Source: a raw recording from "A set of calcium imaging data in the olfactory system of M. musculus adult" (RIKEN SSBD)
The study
The authors use two-photon GCaMP imaging in living adult mice to record sensory neurons, their axon terminals in olfactory bulb glomeruli, and mitral/tufted cells, comparing activity during nasal airflow and during odors at several dilutions.

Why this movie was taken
It is one recording of many, in a tracheotomized mouse under artificial sniffing (one cycle per 0.6 s, inferred). It shows GCaMP3 (brighter when calcium rises) in mitral/tufted cells, inferred to be dendrites in glomeruli. Acetophenone 1:100 (read from the file label) is given for 12 s; stimulus times are not recorded, and onset near 55 s, hence end near 67 s, is only inferred from signal timing in sampled trials of the series. Both panels show the same 282 x 24 µm strip. Top: fluorescence in gray. Bottom: dF/F against the mean of 48-53 s, blurred 4 µm; black no change, red +30%, yellow +80%, white +150% or more, blue -25%, cyan -50%. Each of 292 frames averages 3 scans, 0.096 s apart, covering 48.0-75.9 s of an 81 s recording. No motion or bleaching correction; no breathing trace.

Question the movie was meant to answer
Does calcium in mitral/tufted cells change around the odor period, where and in which direction, and does it vary with the sniff cycle?

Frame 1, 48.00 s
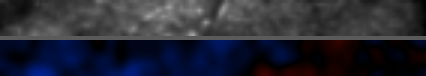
The strip probably crosses the glomerular layer of the olfactory bulb, where mitral and tufted cells, the bulb's output neurons, spread their apical dendritic tufts. Each glomerulus normally gathers axons from sensory neurons expressing one odorant receptor. Those axons release glutamate onto the tufts, directly and through external tufted cells, while periglomerular and granule cells supply inhibition. Calcium enters the dendrites through voltage-gated channels and NMDA receptors, so GCaMP3 brightens with excitation and can dim when inhibition suppresses ongoing firing. Sensory neurons in the nose also respond to airflow itself, so artificial sniffing can drive the circuit rhythmically before any odor arrives. Acetophenone will test which territories are excited or suppressed on top of that drive.

Now, before the inferred odor onset, calcium in most of the tufts is slightly low. Resting GCaMP3 shows a mottled neuropil, brightest just beside a dark oblique cleft that may be a vessel or a glomerular border. On the near side of the cleft, and for the first 15-20 µm beyond it, the signal sits about 5% below its own 48-53 s mean; it is only 1-2% low over the next few tens of µm and 1-3% above its mean from about 60 µm past the cleft. This is probably spontaneous or sniff-linked fluctuation, though slight tissue movement could contribute; one frame cannot reveal sniff phase.

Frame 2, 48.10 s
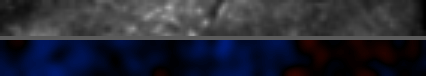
The mitral/tufted dendrites show no calcium event over this tenth of a second. The near side stays 2-5% below its 48-53 s mean, tissue up to about 50 µm beyond the cleft is now equally low, and tissue farther out stays about 1% above. The small patches that shift between the two frames are no larger than flicker, so they do not show individual dendrites switching on or off.

The broad pattern probably persists partly because GCaMP3 reports calcium slowly: a decay constant of about 150 ms has been reported [PMC4429559], so it smooths brief spiking. This interval is also only about a sixth of the inferred sniff cycle, too little to show whether airflow is driving the tufts.

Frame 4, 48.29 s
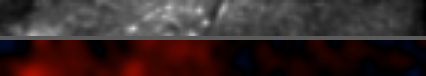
The mitral/tufted dendrites on the near side of the cleft undergo a quick calcium rise before any odor is expected. Their GCaMP3 signal climbs from 2-5% below the 48-53 s mean to 3-5% above it within one tenth of a second, then reaches about 6-9%, most strongly around a bright punctum and in a patch near the outer end of that side. Beyond the cleft, tissue mostly just returns to its mean, so the drive is uneven, or the far side is later.

A rise this fast and broad suggests many dendrites receiving input together. Inhaled air probably activates sensory axons that release glutamate onto the tufts, but spontaneous synchronized bursting could look the same. The puncta hold their positions, which argues against sideways movement, though not a small focus shift. Only repetition every 0.6 s would support sniff coupling.

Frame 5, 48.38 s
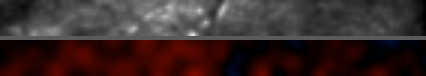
The mitral/tufted dendrites on the near side of the cleft are at the top of a small calcium rise. The tissue next to the cleft holds at about +9% and the middle of the near side at +7%, while the outer end has already slipped from about +6% to +4%; beyond the cleft the signal has only reached +1-4%. Two frames near a maximum could be a brief peak or the start of a plateau, because GCaMP3 lets go of calcium over roughly 0.15 s and blurs the end of firing.

The stronger patch near the outer end falls back within a tenth of a second, and the bright punctum dims slightly while another nearer the cleft brightens. Its tufts may peak earlier than those by the cleft, but changes of a few percent in one frame could equally be noise or a slight focus shift. Less than one inferred sniff cycle has passed, so airflow drive remains untested.

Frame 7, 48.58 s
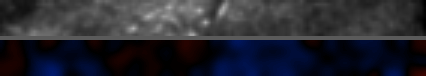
The mitral/tufted dendrites lose their brief calcium rise, and GCaMP3 falls on both sides of the cleft. On the near side, a rise of 4-9% above the mean is mostly gone within one tenth of a second and lies at the mean by the end. Beyond the cleft, the adjacent tissue drops to about 6% below its mean despite having barely risen, so its calcium is low just as the near side passes its mean.

Low, high and low again spans about 0.6 s, one inferred sniff cycle, so airflow-driven glutamate input that lapses between inhalations is plausible. Feedback inhibition from periglomerular and granule cells could help end firing. The fall is about as quick as GCaMP3 can report, given a decay constant near 150 ms [PMC4429559], so an abrupt end to calcium entry can explain it; because it is shared across the strip, a small focus shift may also contribute. One cycle does not establish a rhythm.

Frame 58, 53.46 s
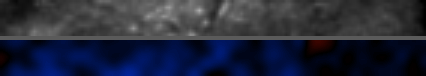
The mitral/tufted dendrites have kept cycling through the whole five seconds, with no lasting gain or loss of calcium. On the near side GCaMP3 makes eight further peaks between 48.86 and 53.08 s, about 0.6 s apart, each usually running from 2-8% below the mean to as much as 8% above it. That regularity at the inferred sniff period makes airflow-timed drive the likely source: in anesthetized mice without odor, two thirds of imaged tufted cells but fewer than a fifth of mitral cells lock to sniffing [PMC7378796], so tufted cells probably dominate here. Tissue movement at the same rhythm remains possible.

The cleft separates two timings. The band just beyond it follows the same rhythm but lags by about 0.07 s, and the delay appears as a step at the cleft rather than a gradual drift along the strip, which suits separate glomerular territories better than tilting. The band also wanders more slowly on its own, from about -9% to +14% at 49.6-50.2 s and back to -9% by 51.07 s, which the near side does not share; patches of ongoing excitation or inhibition could do this.

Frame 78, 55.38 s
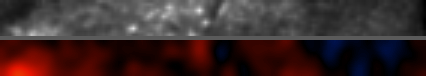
The mitral/tufted dendrites complete another calcium cycle and begin a stronger rise near the inferred odor onset. GCaMP3 on the near side is above its 48-53 s mean at 54.81-54.90 s, falls below it by 55.19-55.29 s, then jumps above it at 55.38 s. About 0.5-0.6 s separates the two rises, in step with the cycles before them and with airflow-timed glutamate input.

The band just beyond the cleft stays low or near its mean during the first rise but joins the second, and dendrites near the outer end of the near side reach roughly +40%, versus about +20% before. Acetophenone may be starting to recruit them, but the outer focus was already active before 55 s and one stronger cycle could be chance. Puncta also sharpen with each rise, gaining contrast faster than the tissue as a whole brightens, so rhythmic focus shifts may contribute, although calcium rising most in a few bright processes would look similar. A lasting increase across cycles would favor odor excitation.

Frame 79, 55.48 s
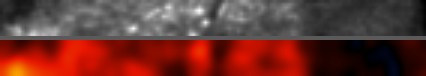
The mitral/tufted dendrites now take up calcium far more strongly than in any earlier cycle, probably as acetophenone-activated sensory axons release glutamate onto their tufts. Within one tenth of a second, GCaMP3 on most of the near side climbs from about +6% to +20-25%, and the outer-end focus reaches about +60%. Such a steep, shared rise suggests many dendrites firing together, with external tufted cells possibly amplifying the input.

The band beyond the cleft rises just as strongly, from about +5% to +22%, but the response stops abruptly about 55-60 µm past it, where resting fluorescence also drops. Tissue farther out only returns from slightly below its mean to near it. That edge probably marks a glomerular border: the band's width fits one glomerulus, whose median effective diameter in mice is about 78 µm [PMC12686850]. Puncta hold their positions and a focus shift alone would hardly explain this size of rise, although the dim far tissue would reveal such a shift poorly. One chance strong cycle is now unlikely, but sustained odor excitation still needs later cycles.

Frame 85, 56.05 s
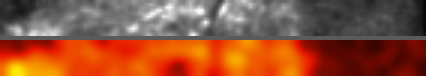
The mitral/tufted dendrites now carry calcium over from one cycle to the next, as expected if acetophenone adds sustained excitation to a sniff-timed drive. On the near side, GCaMP3 peaks near +30% at 55.57 s, sinks to roughly +18-20% by 55.86 s, then climbs to about +40-45% by 56.05 s. Earlier troughs fell below the pre-odor mean, so this raised floor suggests that the second burst of input arrives before calcium has cleared and the slow sensor has recovered.

The band beyond the cleft peaks about a tenth of a second later, near +50%, and still holds roughly +35% when the near side bottoms out. Its tufts probably receive stronger, later or longer glutamate input, or weaker inhibition between sniffs. A uniform focus shift would not easily produce this difference, though it may exaggerate the near-side swing. Far tissue gains only about 10%, possibly from weak input or out-of-focus light. The cleft now separates two response sizes as well as two timings.

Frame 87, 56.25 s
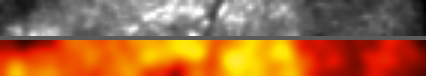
The mitral/tufted dendrites stack a second burst of calcium on what remained from the first, as repeated sniffs of acetophenone would do if glutamate input outpaces calcium clearance. In the last 45 µm before the cleft, GCaMP3 averages about +42%, jumps to +60% within a tenth of a second and then levels off, with the brightest dendrites above +80%. The band beyond the cleft keeps climbing, from +50% to about +74% on average and over +90% at its brightest, well above its first peak near +50%, and again lags slightly. The outer-end focus instead eases from roughly +70% to +60%, so its tufts probably receive earlier or briefer input, or stronger inhibition.

Far tissue rises from about +12% to +25%, strongest in patches separated from the border by a weaker gap. Scattered light from the band should fade with distance, so weak or late local input is now more likely, though low resting fluorescence makes these percentages noisy.

The near side is not one response unit, because its outer part stays near +50%.

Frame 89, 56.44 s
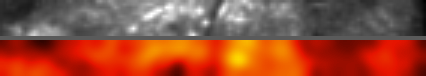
The mitral/tufted dendrites fall from their second calcium peak but keep much of it, as expected if sniff-timed glutamate input pauses while acetophenone excitation builds. In the last 45 µm before the cleft, mean GCaMP3 drops from about +60% to +42% in 0.2 s, a pace that sensor decay and calcium clearance could explain after firing slows. At about the same point in the previous cycle (55.86 s) the near side held only +18-20%, so the floor has risen sharply here. The outer part falls proportionally a little further, to about +27-31%, suggesting briefer input or stronger inhibition, though a focus shift may add to the fall.

The band falls by a similar fraction, from about +74% to +53%, and only a focus about 15-20 µm past the cleft stays near +75%. Far tissue behaves differently: it peaks near +29% at 56.34 s, while the band is already falling, and still holds about +26%. Scattered light from the band should have fallen with it, so weak, delayed local input is more likely.

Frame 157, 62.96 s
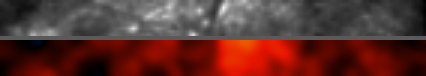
The mitral/tufted dendrites reach their maximum within the first few odor sniffs and then lose much of the response, although acetophenone is probably still present, while the band just beyond the cleft keeps a sustained calcium elevation. The near side peaks at about +50% from 56.15 to 57.40 s and declines steadily, so that it now swings between about +6-8% and +20% per cycle. The band peaks one burst after the near side first tops out, at about +87% at 56.92 s with troughs still above +50%, and declines more slowly; its cycles now run from about +20% to +40%. Far tissue also peaks at 56.92 s, near +36%, and has sunk to roughly +5-15%.

Averaged over cycles, the near side keeps under a third of its early response and the band almost half, as in three other trials of this field. Such uneven decline suggests that the band's glomerulus receives stronger or less adapting input; bleaching alone would be more uniform. In other work, lasting exposure habituates glomeruli mainly by adapting the sensory neurons [PMC4585128], whereas repeated odor pulses reduced bulb output while input stayed stable [PMC8474650]. Presynaptic and lateral inhibition are further candidates, and this movie cannot separate them.

Sniff-timed modulation persists, with the band still lagging the near side by about 0.05-0.1 s. Puncta still sharpen with the rise, so focus shifts may contribute to the now-small near-side swing.

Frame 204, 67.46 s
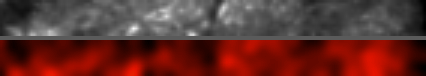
The mitral/tufted dendrites in the band beyond the cleft sustain their odor response for another four seconds, then lose much of it around the inferred odor end, probably as acetophenone-driven glutamate input wanes. GCaMP3 there still peaks at about +40% at 66.50 s and +35% at 66.89 s, much as at 62.86 s, but falls to about +14% by 67.27-67.37 s and recovers little by 67.46 s. About one inferred sniff earlier, at 66.89 s, the band was near +35% while the near side was about as active as now, so sniff phase alone does not easily explain the loss. A delayed rise could still follow.

The near side, steady at about +5% to +20% per cycle since 63 s, dips to about +3%, then rebounds to roughly +12-15%, suggesting that airflow drive persists. The far outer patch meanwhile climbs from about +11% to +21%; release from lateral inhibition, a response to odor removal or delayed input are possible causes. Opposite changes in the band and far tissue argue against a uniform focus shift.

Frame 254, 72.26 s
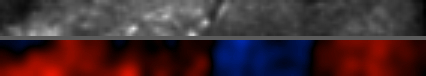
The mitral/tufted dendrites in the band beyond the cleft have gone from odor excitation back to their pre-odor range over the five seconds since the inferred odor end. Calcium did not drop in one step: GCaMP3 fell almost to its mean by 68.52 s, then weak cycles returned, with peaks of about +29% at 68.81 s and +20% up to 70.72 s, before sinking to about -8% now. That low is no deeper than the band's pre-odor troughs, near -9%, so it looks like the band's usual slow wandering rather than an odor-evoked undershoot, although weakened input or lingering inhibition could share in it. The dip fills the same territory that responded and ends at the same border.

Far tissue does the opposite. From about 67.4 s it climbs from roughly +12-15% to +36% at 68.90 s, as high as at any time during the odor, and has eased to about +13% now. Other trials of this field also show the far territory rising as the odor response of the band ends, so its dendrites probably respond to odor removal, by release from inhibition or rebound. Juxtaglomerular cells that respond at odor offset are known but uncommon [PMC3578271].

The near side still cycles every 0.6 s between about -3% and +15%, so airflow drive probably persists.

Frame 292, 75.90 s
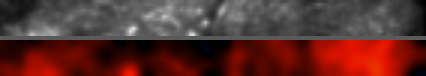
The mitral/tufted dendrites in the band beyond the cleft have left their brief low and cycle again. GCaMP3 there jumps to about +18% by 73.02 s, then swings between about 0% and +18%, like its earlier pre-odor fluctuations but slightly raised. No lasting inhibition therefore follows the odor here.

The near side keeps cycling every 0.6 s between about -4% and +10%; in the last cycle it falls slightly below its mean by 75.61-75.71 s and rebounds by 75.90 s. The band peaks at 75.42 s, just after the near side, and far tissue at 75.61 s. The band's lag averages about 0.08 s, as before and during the odor, so each territory probably has its own fixed input timing or inhibition, though motion that differs between them could mimic it.

Far tissue climbs back from about +13% to +33-36% at its peaks, about equal to its maximum during the odor, and stays near +20-25% between them. It has therefore been raised for most of the time since the odor ended. A slow offset response or rebound excitation is the likelier reading, because the rise began as the band's odor response ended; focus drift over dim tissue cannot be excluded. The band and far tissue now rise together, so release from the band's lateral inhibition poorly explains the far rise.

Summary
Sensory axons probably excite mitral/tufted dendrites in glomeruli with each artificial sniff, and acetophenone adds to this drive. Before the odor, GCaMP3 on the near side of the cleft cycled every 0.60 s by about 10% from trough to peak. The band beyond the cleft followed about 0.07 s later, with slower wandering of its own.

A strong, shared calcium rise began at 55.38-55.48 s. Successive bursts built on each other, reaching about +50-60% on the near side by 56.15 s and +87% in the band at 56.92 s, with brighter spots above these averages. The near side then declined to +6-20% by 62.96 s, whereas the band kept cycling up to about +40% until roughly 67 s. Sensory adaptation, presynaptic inhibition and lateral inhibition could explain this uneven decline.

The band then fell toward baseline through weak cycles at 69-71 s; its low near 72 s, about -8%, matches its pre-odor lows and is not an odor-evoked undershoot. Far tissue peaked near +36% early in the odor, sank to about +12%, and rose again to about +36% as the odor ended, staying mostly raised to the end.

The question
The movie answers most of it. Calcium clearly rises around the inferred odor period on both sides of the cleft from 55.48 s, with the sustained part mainly in the band. Far tissue responds more weakly, and rises again at the inferred odor end. No territory falls below its pre-odor mean during the odor, so odor suppression is not seen. Three other trials of this field show the same order: shared onset, faster near-side decline, band loss near 67-68 s and a far rise around that time.

Calcium varies with a 0.60 s cycle before, during and after the odor, which matches the inferred sniff period. The band's relative swing about doubles during the odor, which supports a neural part. The near side's relative swing changes less, and its puncta sharpen with each cycle more than during the larger odor rise, so focus shifts may supply some of it. Without a breathing trace, sniff phase cannot be assigned. Odor timing is inferred, and no odor-free trial was available to separate acetophenone from a flow change.

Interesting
1. The near side and band start together but decline differently (55.48 versus 62.96 s). They may be glomeruli whose receptors differ in acetophenone affinity or adaptation. The difference recurs in the other trials and is fairly certain; the cause is not. Image sensory axon terminals in the same glomeruli across dilutions, then block presynaptic inhibition.

2. The band cycles 0.05-0.1 s after the near side before, during and after the odor, in all four trials, and the delay appears as a step at the cleft. Territories probably have their own sniff timing, through input or local inhibition; a tilt would more likely give a gradual change. Confidence is moderate, because the lag is under one frame and movement could still differ between territories. Record airflow, add a calcium-insensitive reference fluorophore, and average many sniffs.

3. Far tissue rises as the odor ends (67.4-68.9 s) and stays mostly raised. The recurrence in other trials, beyond a border about 65-70 µm past the cleft, makes an offset or rebound response likelier than focus drift. Glomerular offset responses are known but rare [PMC3578271]. Confidence is moderate. Record longer, vary odor duration, and include odor-free trials and motion-corrected volumes.

